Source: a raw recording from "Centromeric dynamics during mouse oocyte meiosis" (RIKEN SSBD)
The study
The dataset is a set of confocal time-lapses of live mouse oocytes in meiosis, concerned with SUMO, PIAS ligases, Sgo2 and PP2A at centromeres, and with centromeric cohesion.

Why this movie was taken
It is one of several recordings of oocytes expressing mEGFP-PIAS1, a tagged SUMO ligase; the set also has oocytes expressing a dominant-negative form, PIAS1(dn) (C350S). This one is the non-mutant fusion. Left panel: green is mEGFP-PIAS1, magenta is H2B-mCherry (chromosomes), as a maximum projection of 10 planes 2.7 µm apart, so depth is lost. Right panel: transmitted light, middle plane only. Field 30 µm, 0.094 µm per pixel; 104 frames about 9.46 min apart, 0 to 973.9 min. The stage at the first frame is not recorded, and no treatment is stated. Nineteen frames are missing and black. Whole-field jumps are probably the microscope re-centring. Images are smoothed, with gamma 0.8 and fixed contrast per channel for this movie, so a weak channel may show mostly background; bleaching is uncorrected. The recording was not chosen for what it shows.

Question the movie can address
Where, if anywhere, is mEGFP-PIAS1 signal seen relative to the chromosomes, and does this change over time?

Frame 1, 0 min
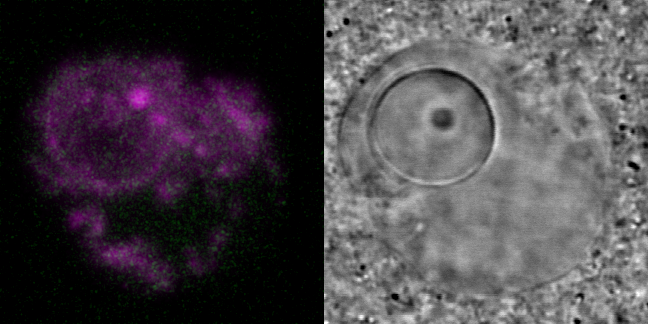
This mouse oocyte is still in prophase I: its nucleus, the germinal vesicle, is intact, about 25 µm across, with a smooth boundary against the granular cytoplasm and a prominent nucleolus of about 12 µm. In such oocytes, homologous chromosomes are paired as bivalents held together by crossovers and arm cohesion. When Cdk1 becomes active, the envelope breaks down, the nucleolus disperses, chromosomes condense and a spindle assembles. At anaphase I, separase cleaves arm cohesin, while Sgo2 with PP2A protects centromeric cohesin so that sister chromatids stay together until meiosis II. SUMO ligases such as PIAS1 may tune this centromeric machinery, so the recording asks where mEGFP-PIAS1 sits relative to the chromosomes as meiosis proceeds.

The chromatin, marked by H2B-mCherry, is not yet resolved into individual bivalents. It forms a diffuse shell over and around the nucleolus, patches toward the nuclear periphery and several brighter foci, probably compact heterochromatin such as clustered pericentromeres. The shell hints at the surrounded-nucleolus state typical of oocytes nearing competence to resume meiosis, but the projection cannot settle this.

mEGFP-PIAS1 is dim but clearly nuclear, and within the nucleus it follows the chromatin. It is strongest over the H2B-rich patches, shell and foci, roughly a third as strong in chromatin-poor nucleoplasm, and weaker still in the cytoplasm. PIAS1 therefore probably binds chromatin in the resting oocyte. In other mouse oocytes SUMO itself sits on pericentromeric heterochromatin and along the rim around the nucleolus (PMC9194678). Separate centromeric spots are not resolved here.

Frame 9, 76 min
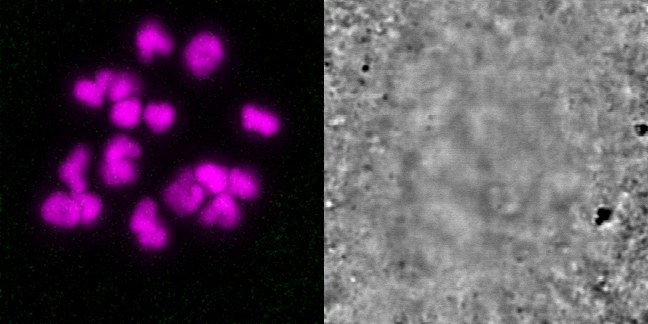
The oocyte has resumed meiosis: its germinal vesicle broke down between 19 and 28 min, when the smooth nuclear boundary and large nucleolus disappeared, presumably under rising Cdk1 activity. A granule-poor zone persists where the nucleus was, with a thin curved outline still visible along parts of it at 47–57 min, perhaps remnant membrane, so organelles have not yet fully invaded it.

Condensation was fast. H2B-mCherry chromatin was already drawing into strands at 19 min, formed tangled threads at 28 min, thick segments by 47 min and compact, mostly separate bodies by 66 min. These are probably bivalents; neighbours overlap in projection, so the expected 20 cannot be counted. H2B brightens as chromatin packs tighter, though continued expression could contribute. From 47 to 76 min the bivalents spread from about 16 to 22 µm across, probably pushed apart by newly assembling microtubules, which are unlabelled.

PIAS1 left the chromatin before visible breakdown. Its nuclear, chromatin-linked mEGFP signal was still strong at 9 min, fell to about a quarter by 19 min while the nuclear outline and nucleolus were intact, and was gone by 28 min. Early leakage through the envelope or active release from chromatin could explain this, followed by dilution into the much larger cytoplasm. No chromosomal or centromeric enrichment emerges on the condensed bivalents.

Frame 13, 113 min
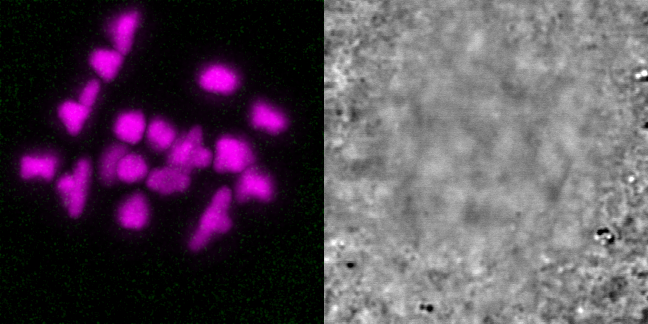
The bivalents are now being rearranged and apparently pulled, as expected in early prometaphase I. At 85 min they had shifted but were still mostly rounded; by 104 min several had become elongated, with tapered or cross-like outlines, and they remain so at 113 min. Microtubules have probably begun to engage the chromosomes, stretching homologues that crossovers and arm cohesion still hold together. Rotation into side view, further compaction or overlap in projection could account for some of these shapes.

The bivalents now span about 25 by 22 µm, slightly wider than before, with no metaphase plate. In other mouse oocytes, bivalents spread over a multipolar microtubule mass before a bipolar spindle matures, and stable attachments come hours later; this scatter fits that stage. The granule-poor zone still surrounds them, so the forming spindle region probably continues to exclude organelles.

mEGFP-PIAS1 remains sparse speckle on and off the chromosomes, with no consistent paired spots or bivalent ends that would indicate centromeres.

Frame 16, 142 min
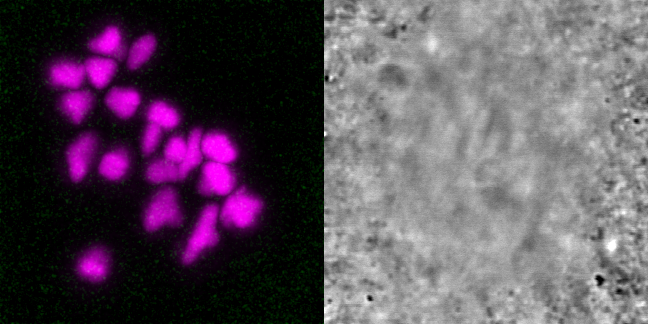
The bivalents are gathering from an all-round scatter into an oblique band, an early sign that the spindle is becoming bipolar. After 123 min, two outlying bivalents appear to move about 3 µm in toward the rest. By 142 min most bivalents lie in a zone about 24 by 14 µm, narrowed along one axis, while one remains apart, several micrometres off the band's flank. Many elongated bivalents tilt steeply across the band, as expected if microtubules pull homologues toward opposite poles. That shared tilt was already emerging at 113 min, so alignment builds gradually. In other mouse oocytes, bivalents gather into a belt around the elongating spindle about two hours after envelope breakdown, with stable kinetochore attachment following later; the timing here fits, but the spindle is unlabelled and rotation in projection could contribute.

The band is still loose, not a metaphase plate. mEGFP-PIAS1 shows no enrichment on chromosomes or at bivalent ends as the chromosomes reorganise.

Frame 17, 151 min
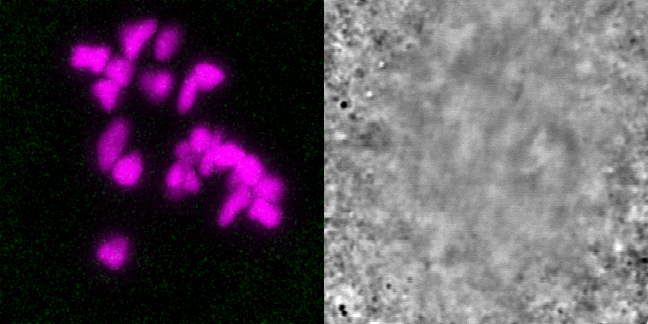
The bivalents are still being actively rearranged: rather than tightening evenly, the loose band has partly reorganised into an uneven arrangement. At one end, a group of bivalents has drawn together into a crowded arc about 13 µm long, while the others remain spread out. A linked-looking pair that had sat beside this group now lies about 3.5 µm farther away, after allowing for a shift of the whole set, leaving a chromosome-poor gap between. Short-lived microtubule attachments, sliding along spindle fibres and motor forces probably drive these moves. An emptier centre would fit the prometaphase belt described in mouse oocytes, where bivalents surround the young spindle, but the projection could produce this by rotation or overlap.

Elongated bivalents in both groups keep a similar tilt, supporting a shared pulling axis. The outlier has not joined, still about 8 µm from its nearest neighbour. mEGFP-PIAS1 shows no chromosomal enrichment.

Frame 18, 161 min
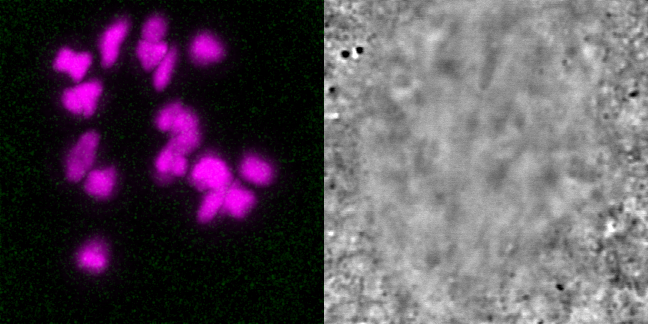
The bivalents are still moving individually, and alignment has not advanced: the band seen at 142 min has loosened into an open, ring-like layout. After allowing for a shared drift, the linked-looking pair moved another 3 µm or so away from the crowded arc and split, its members now about 4 µm apart. They were therefore probably two neighbouring bivalents, not one connected structure. The arc has also broken into a hooked group and a separate cluster, leaving a chromosome-poor centre about 6 µm across.

This favours the prometaphase belt, with bivalents probably carried around the surface of the young spindle by motors and attachments that keep forming and releasing, though rotation in projection remains possible. Several elongated bivalents keep their tilt, so the presumed pulling axis persists while positions change. The outlier remains about 7 µm from its nearest neighbour, so it has not clearly joined.

mEGFP-PIAS1 still shows no enrichment on chromosomes or at their ends.

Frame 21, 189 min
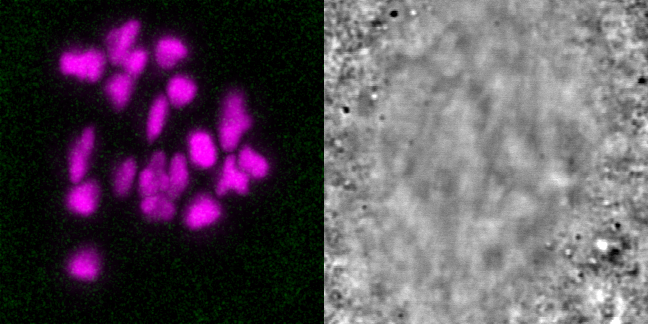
The bivalents are still being shuffled. The chromosome-poor centre at 161 min has been entered by several of them, so that ring was transient. This weakens it as evidence for a prometaphase belt, although bivalents on the near or far side of a spindle would also project into the gap. The hooked group had broken up by 180 min. By 189 min, a bright oval bivalent had separated from the neighbouring cluster. Tracking individual bivalents is uncertain, but such rearrangement fits attachments that keep forming and releasing.

Several slender bivalents, both central and peripheral, now lie nearly parallel. This strengthens the case for a shared pulling axis and suggests that homologues are coming under opposing tension before they align at an equator. The main group still spans about 19 µm in both directions, with no plate. The outlier is about 6 µm from its nearest neighbour, at most slightly closer.

mEGFP-PIAS1 shows no enrichment on chromosomes or at the ends of these better-separated bivalents.

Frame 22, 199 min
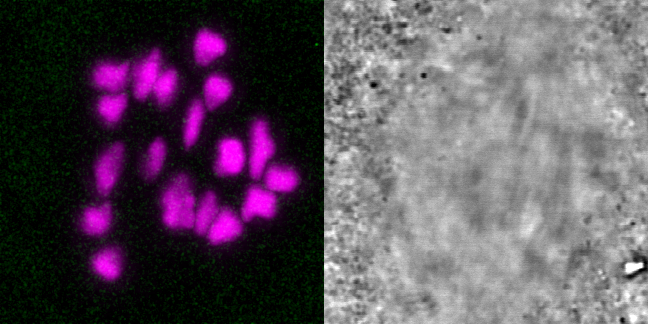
The bivalents are still being rearranged individually, and the outlier is now approaching the main group. Its distance from its nearest neighbour fell from about 6 to 4 µm; after allowing for shared drift, both moved to close the gap. Its path is consistent with capture by microtubules or carriage along them, though motion in depth is unseen.

Others moved 2–3 µm: a slender bivalent left the lower cluster toward the centre, while one in the upper group moved outward. Such opposing moves rule out rotation of a rigid set as the sole explanation and fit attachments that remain labile.

Most slender bivalents keep their common tilt. Fine streaks in the granule-poor zone, faint at 189 min and clearer now, run nearly parallel to it. They are probably spindle microtubule bundles, strengthening the case for a shared pulling axis. There is still no plate: the main group spans about 20 µm both ways.

mEGFP-PIAS1 shows no chromosomal or centromeric enrichment.

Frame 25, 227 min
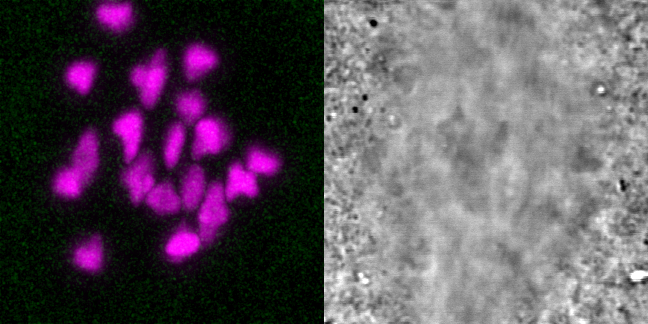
The bivalents are still failing to align, and the outlier's apparent approach to the main group has reversed: its gap to the nearest bivalent grew from about 4 to 6.5 µm by 217 min, then to about 7 µm. Any capture at 199 min was therefore not lasting. At the opposite end of the set, another compact bivalent now sits about 6 µm from its neighbours, having probably drawn away over the last two frames.

Both stragglers lie toward opposite ends of the presumed pulling axis and stay rounded, while many central bivalents are elongated along it. Probably one-sided pulling carries the stragglers poleward, whereas opposing pulls stretch the central ones; viewing angle could also make bivalents look compact.

In the lower cluster, the largest body separated into at least two bivalents by 217 min, and a slender neighbour moved inward. There is still no plate, consistent with attachments being corrected.

mEGFP-PIAS1 shows no enrichment on stretched or rounded bivalents.

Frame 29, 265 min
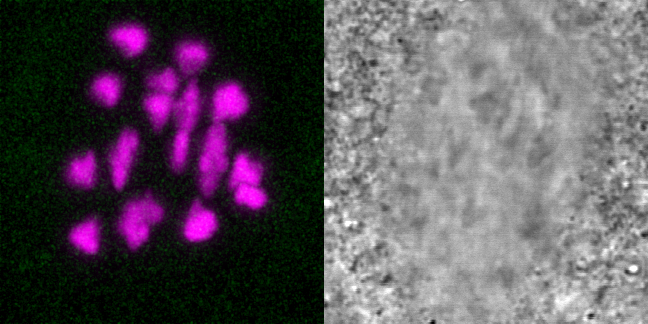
The bivalents are slowly drawing together, though they still lack a plate about four hours after envelope breakdown. The two stragglers at opposite ends of the presumed pulling axis came closer steadily, from about 22 to 18.5 µm apart, and each now sits about 5 µm from its nearest neighbour. The width of the set also shrank, from about 21 to 18.5 µm. This fits congression along spindle microtubules and reverses the stragglers' poleward drift, although tilting in depth could shorten the projected distance.

Slender bivalents near the centre lie nearly parallel, some end to end, while compact ones occupy much of the periphery. Probably more homologue pairs are under opposing tension, but individual tracking is unreliable and overlap may lengthen some bodies. The lower cluster has broken up, and the pair at one flank changed its relative orientation, so attachments probably remain labile.

mEGFP-PIAS1 still shows no enrichment on chromosomes or at stretched bivalent ends.

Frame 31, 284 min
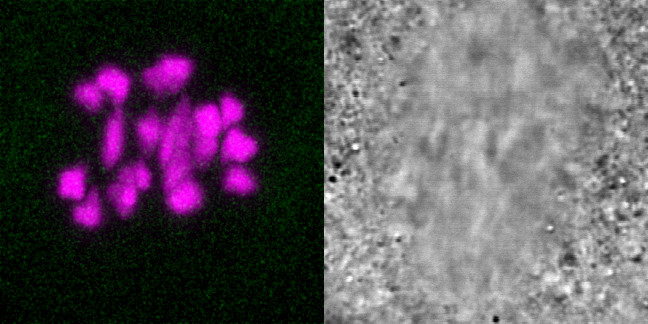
Congression has accelerated: the bivalents are converging from the two pole-facing sides toward the middle, about 4.3 h after envelope breakdown. Their spread along the presumed pulling axis shrank from about 21.5 to 20 µm by 274 min, then to 16 µm by 284 min, while the width across it stayed near 18.5 µm. The former stragglers, now about 12 µm apart instead of 18.5 µm, each lie close to a neighbour.

A slender bivalent at one flank remains about 5.5 µm long, so tilting of the whole spindle is unlikely to explain the shortening. Probably chromosome-arm motors and stabilising kinetochore attachments are balancing forces from the two poles. A compact bivalent has moved against the stretched central ones, and the flank pair has separated slightly, so individual rearrangement continues. There is still no plate.

mEGFP-PIAS1 shows no chromosomal or centromeric enrichment during this convergence.

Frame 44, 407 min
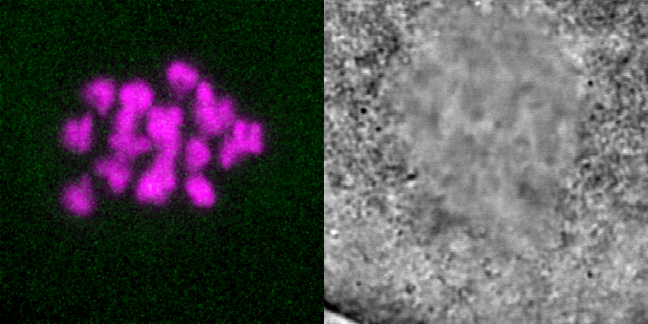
The bivalents moved closer to an equator but did not hold that alignment, so the oocyte remains in prometaphase I about 6.4 h after envelope breakdown. The acceleration noted at 284 min did not continue: spread along the presumed pulling axis rebounded to about 18 µm at 293 min, fell to 12–13 µm at 369–388 min, then widened to about 14.5 µm. Width across it stayed near 18.5–19 µm.

At 321–340 min, many bivalents lay in two bands on opposite sides of the middle, with a gap at one flank that closed by 369 min. A flank bivalent then drew away again. This probably reflects unstable or uneven kinetochore attachments. The remaining bivalents are mostly stubby or lobed rather than slender, possibly from weaker tension, tilting or overlap. In many other mouse oocytes a plate has formed by this time, so alignment seems slow, but its cause is unknown.

The chromosome mass stays centred about 20 µm from the visible cell edge, without clear migration toward it. mEGFP-PIAS1 has risen in the cytoplasm, as expected if the injected construct is still being translated. It is now slightly brighter over the bivalents than between them, by about a fifth. That excess is small enough that bleed-through could contribute, and no discrete centromeric spots are visible.

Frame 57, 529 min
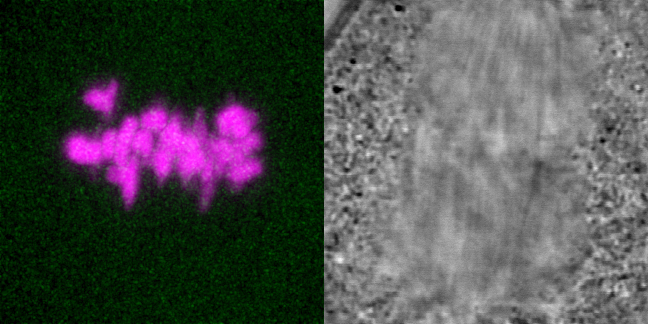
The oocyte has a metaphase-like plate about 8.5 h after envelope breakdown, but at least one bivalent is still unaligned. At 444–473 min the bivalents lay rounded and well separated over about 18 µm in a near-circular granule-poor zone, as in a view along the spindle axis. By 511 min they formed an 18 by 7 µm band, with fibres running lengthwise through the elongated zone on both sides. The unchanged width and the newly placed cell edge suggest that the spindle turned side-on, probably as the oocyte rolled, so when the plate formed is unknown. The widening I read at 407 min as lost alignment was probably partly tilt.

Tapered spikes along the fibres are probably centromeric ends drawn poleward, while crossovers and arm cohesion hold the homologues together. The off-plate bivalent stays about 5 µm from the equator, with stretched points, so it may be attached but unevenly pulled.

mEGFP-PIAS1 is now clearly on the bivalents. In the end-on view at 463–473 min small patches sit on most of them, and by 511–529 min the plate and the off-plate bivalent are about 1.5 times as bright as the surrounding cytoplasm. The signal is spread over the plate rather than confined to its tips, so it does not yet single out centromeres, and the spindle itself is not enriched. Bivalents equally bright in H2B lacked it hours earlier, so binding or available protein has increased.

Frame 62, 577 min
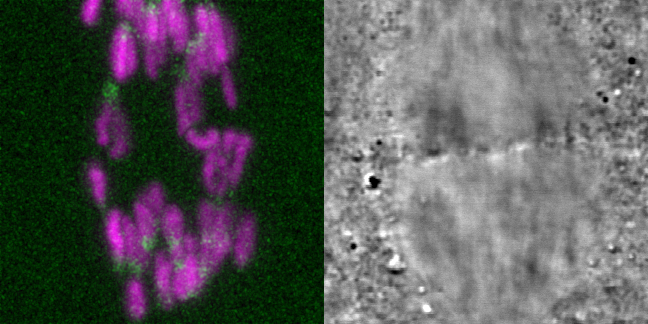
The oocyte has entered anaphase I, about 9.3 h after envelope breakdown. At 548 min homologues were still joined and at least three bivalents lay off the plate; whether these aligned before onset was not captured. By 577 min the chromosomes form two main groups about 20 µm apart, presumably because APC/C activated separase and arm cohesin was cleaved. Several lag between them, and one curved arm still touches a chromosome heading the other way. Some laggards show paired arms that splay behind and converge poleward, as expected if sisters remain held at centromeres. A beaded line across the spindle's middle is probably overlapping midzone microtubules.

mEGFP-PIAS1 changes from a spread over the bivalents to discrete patches. At 548 min, before separation, it was still about 1.5 times background across the plate, with a few brighter specks, including a short streak along one tapered, pole-facing tip. By 577 min distinct patches mark pole-facing chromosome ends and one sits just beyond a laggard's H2B signal, in the kinetochore or pericentromere region, while chromosome arms are barely above background. PIAS1 therefore concentrates at these ends around anaphase onset, from a chromosomal pool already present. It could locally promote SUMOylation as cohesion is partitioned, but its function is not shown here.

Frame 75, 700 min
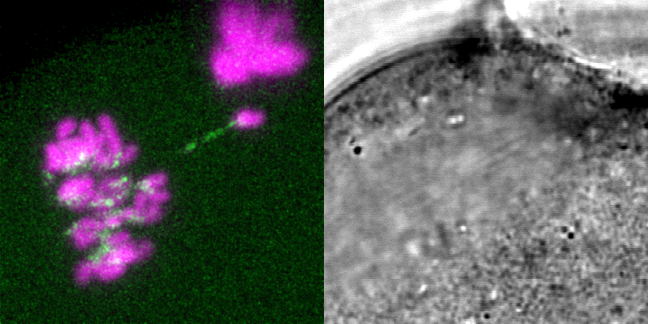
The oocyte has completed anaphase I and is building a second spindle. At 586 min a rounded compartment holding one chromosome set was being partitioned from the oocyte, with trailing chromosomes near the boundary, so first polar body extrusion was under way. The retained chromosomes packed into a crescent by 596–643 min, loosened at 652 min and by 671 min lay scattered as short bodies across the 30 µm field. By 700 min most had regathered into a band about 16 µm long, lying across faint spindle-like fibres, with one stray about 8 µm away. This looks like prometaphase II congression, though spindle rotation could contribute. The compact H2B mass at the cell border is probably the polar body chromatin.

mEGFP-PIAS1 intensified on the retained chromosomes, peaking at 643–652 min, with bright end patches and threads through 690 min, then weaker. By contrast the polar body chromatin carries little. At 596 min a separate patch without H2B lay between the crescent and the cell border, perhaps a midzone or midbody remnant. At 690 min the stray's beaded thread, lacking visible H2B, spanned the roughly 7 µm gap to the main group; at 700 min it was about 5 µm long and ended free. This is probably stretched pericentromeric chromatin or kinetochore material under pull. Other work implicates SUMO and PIAS in maintaining pericentromeric cohesin after anaphase I (PMC12436617). This timing fits, but tagged-protein expression may exaggerate the threads.

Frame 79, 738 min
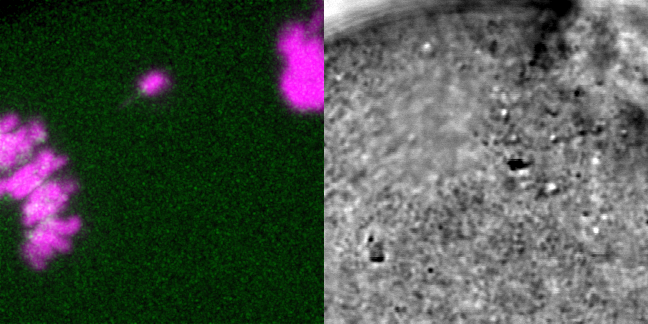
The retained chromosomes have assembled a metaphase II-like plate with one chromosome left out, and mEGFP-PIAS1 stays on that plate while its threads disappear. The band narrowed from about 8 to 5 µm by 719 min and has stayed a loose plate, its bodies lying side by side along the presumed spindle axis, as expected if sister kinetochores are being pulled toward opposite poles. Spindle rotation may contribute to the narrowing.

The stray remains 8–11 µm from the plate. The probable polar body chromatin moved about 8 µm farther from the stray, and at least as much from the plate, so either the spindle or the polar body shifted.

The threads and brightest end patches faded by 719 min, though the cytoplasmic background did not, so bleaching alone is unlikely. The plate nevertheless remains about 1.6 times as bright as the cytoplasm at 719–738 min, with small patches concentrated toward the equator, where sister centromeres held together by pericentromeric cohesin would lie. PIAS1 is thus reduced and redistributed rather than lost. The stray's thread was still traceable for several micrometres at 728 min but much dimmer, so PIAS1 faded from it before any clear recoil; a faint stub remains. Relaxation of stretched material or partial release of PIAS1 could both contribute.

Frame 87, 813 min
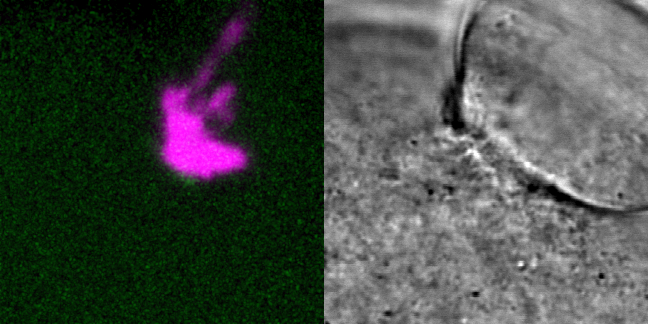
The oocyte kept a metaphase II-like plate while it stayed visible, with sister pairs lying side by side through 775 min; it then left the field, so arrest or chromatid separation cannot be judged. mEGFP-PIAS1 remained on that plate, about 1.4–1.5 times as bright as the cytoplasm and declining only slowly. The stray remained unaligned, at most 2–3 µm closer. At 766 min its chromatin formed a V, with a faint mEGFP-PIAS1 stub extending from the apex toward the plate. This suggests sisters joined at a centromere with splayed arms, perhaps under one-sided pull, although it looked compact again by 775 min.

The gap between stray and polar body chromatin grew from about 10 to 16 µm, so spindle and polar body probably continued shifting relative to each other. A smooth, rounded compartment supports the first polar body identification. Its clumped chromatin lies mainly along the oocyte-facing border, with a strand about 9 µm long extending inward, probably unpacked or stretched chromosome material.

At 804–813 min a faint mEGFP-PIAS1 patch, 2–3 µm long, appears along the clump's oocyte-facing edge, at the boundary between polar body and oocyte. The rest of the polar body chromatin carries little.

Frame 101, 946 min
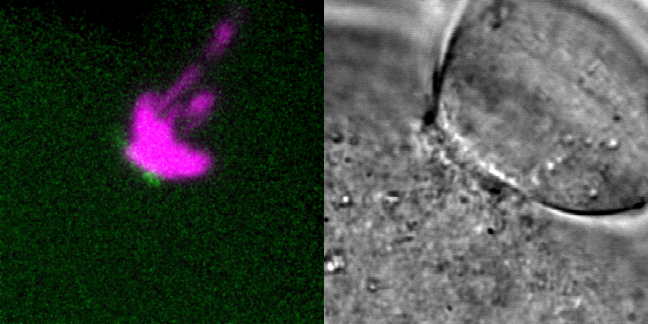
MEGFP-PIAS1 is gradually accumulating along the boundary between polar body chromatin and oocyte. The short patch on the clump's oocyte-facing edge lengthened to a continuous rod about 7 µm long and 2 µm wide by 841–851 min, then kept its length while brightening, most at one end. About half of the rod overlaps the H2B edge in projection and half lies beyond it. The rest of the cytoplasm did not brighten similarly, so this suggests local binding or clustering. The rod could be a row of pericentromeric or kinetochore material facing the oocyte. However, its straight course along the cell boundary also fits a midzone or midbody remnant left by polar body extrusion, and projection hides its depth.

The chromatin remains clumped, and no round interphase-like nucleus forms. By 860 min its inward strand was no longer continuous: an outer piece lay beyond a 1–2 µm gap, which persisted, suggesting parting or local thinning. Granules also outlined a rounded region inside the polar body by then, possibly a vacuole or an early sign of fragmentation.

The retained plate remains out of view, so metaphase II arrest and PIAS1 there cannot be assessed.

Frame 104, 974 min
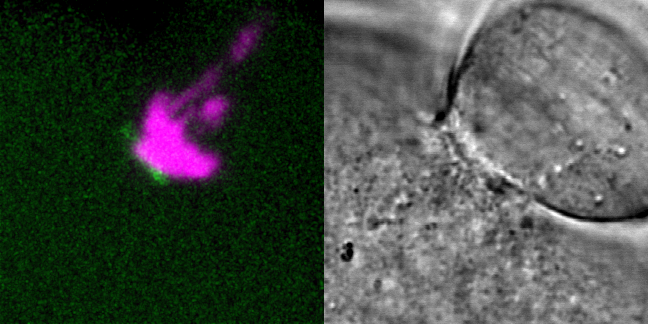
The polar body is nearly static, and mEGFP-PIAS1 stays bound or clustered beside its chromatin rather than spreading over it. The rod on the clump's oocyte-facing edge persists in every frame at about the same length, 7–7.5 µm, and nearly the same brightness, so the earlier accumulation has almost levelled off. Its brightest end stays the same. The rod, chromatin and cell boundary shift together by about 1 µm, so this cannot distinguish pericentromeric material from a midzone or midbody remnant.

The chromatin is still clumped, without a round nucleus, and the strand's gap remains. The strand leans only slightly farther from the oocyte, perhaps as the polar body slowly deforms or turns.

Overall, PIAS1 covered germinal vesicle chromatin, left it around envelope breakdown, reappeared over bivalents before anaphase I, concentrated at pole-facing chromosome ends in anaphase I, peaked before the second plate and was still present, more weakly, on that plate. With the plate out of view, metaphase II arrest and later PIAS1 in the oocyte remain untested.

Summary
This mouse oocyte matured from prophase I to a metaphase II-like state, using spindle forces to align chromosomes and, presumably, stepwise cohesin cleavage to separate them. The germinal vesicle broke down between 19 and 28 min, and chromatin condensed into compact bivalents by 66 min. They were repeatedly rearranged through 227 min, and by 265 min several lay stretched in parallel, probably under opposing pulls on homologues still joined by crossovers and arm cohesion. A metaphase-like plate was seen side-on at 511–529 min, with bivalents still off it at 548 min. Anaphase I was under way by 577 min with laggards, some with arms splayed as if sisters remained joined at centromeres, and polar body extrusion was under way at 586 min. Retained chromosomes packed, scattered by 671 min, regathered by 700 min and formed a plate by 719 min, leaving one chromosome out. The plate left view after 775 min, so metaphase II arrest is untested; clumped polar body chromatin remained until 974 min.

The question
The movie answers this for one oocyte, with clear changes over time. At 0–9 min mEGFP-PIAS1 was nuclear and followed the chromatin. It had largely left by 19 min, before the nuclear outline disappeared. Through prometaphase no chromosomal excess could be told from bleed-through; by 407 min it was about a fifth above background. By 463–473 min patches sat on most bivalents, and the plate was about 1.5 times background at 511–548 min. Patches marked pole-facing ends by 577 min, peaked at 643–652 min with threads through 690 min, then weakened. The second plate still carried PIAS1, concentrated near its equator, at about 1.6 times background at 719–738 min and 1.4 at 775 min. From 841 min a 7 µm rod lay along the polar body–oocyte boundary. A pericentromeric location is likely but unproven without a centromere marker. Cytoplasmic signal rose from very low levels after breakdown, so early weak binding could be hidden.

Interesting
1. At 690 min a PIAS1 thread without visible H2B spans the roughly 7 µm gap between the stray and the other chromosomes; at 700 min it is about 5 µm long with a free end. It may be stretched pericentromeric chromatin or kinetochore material. The thread is certain; its identity is not. Label major satellite DNA and CENP-C, cut kinetochore fibres by laser to test for recoil, and compare lower expression and endogenous PIAS1.

2. PIAS1 left germinal vesicle chromatin before visible envelope breakdown, then returned to bivalents before anaphase I. Rising Cdk1 activity might release it, but continued translation of the construct complicates the return. I am confident of the sequence, not the cause. Track a nuclear-import reporter alongside PIAS1, inhibit Cdk1 briefly, measure turnover by FRAP and compare with PIAS1(dn).

3. Anaphase I began within about 30 min of bivalents lying off the plate, and laggards followed. The checkpoint may tolerate few unaligned bivalents, as reported in other mouse oocytes (PMC3898714); PIAS1 expression or imaging could contribute. I am moderately sure, as final alignment was missed. Image Mad2 and securin at shorter intervals with uninjected and H2B-only controls, and score aneuploidy in metaphase II spreads.

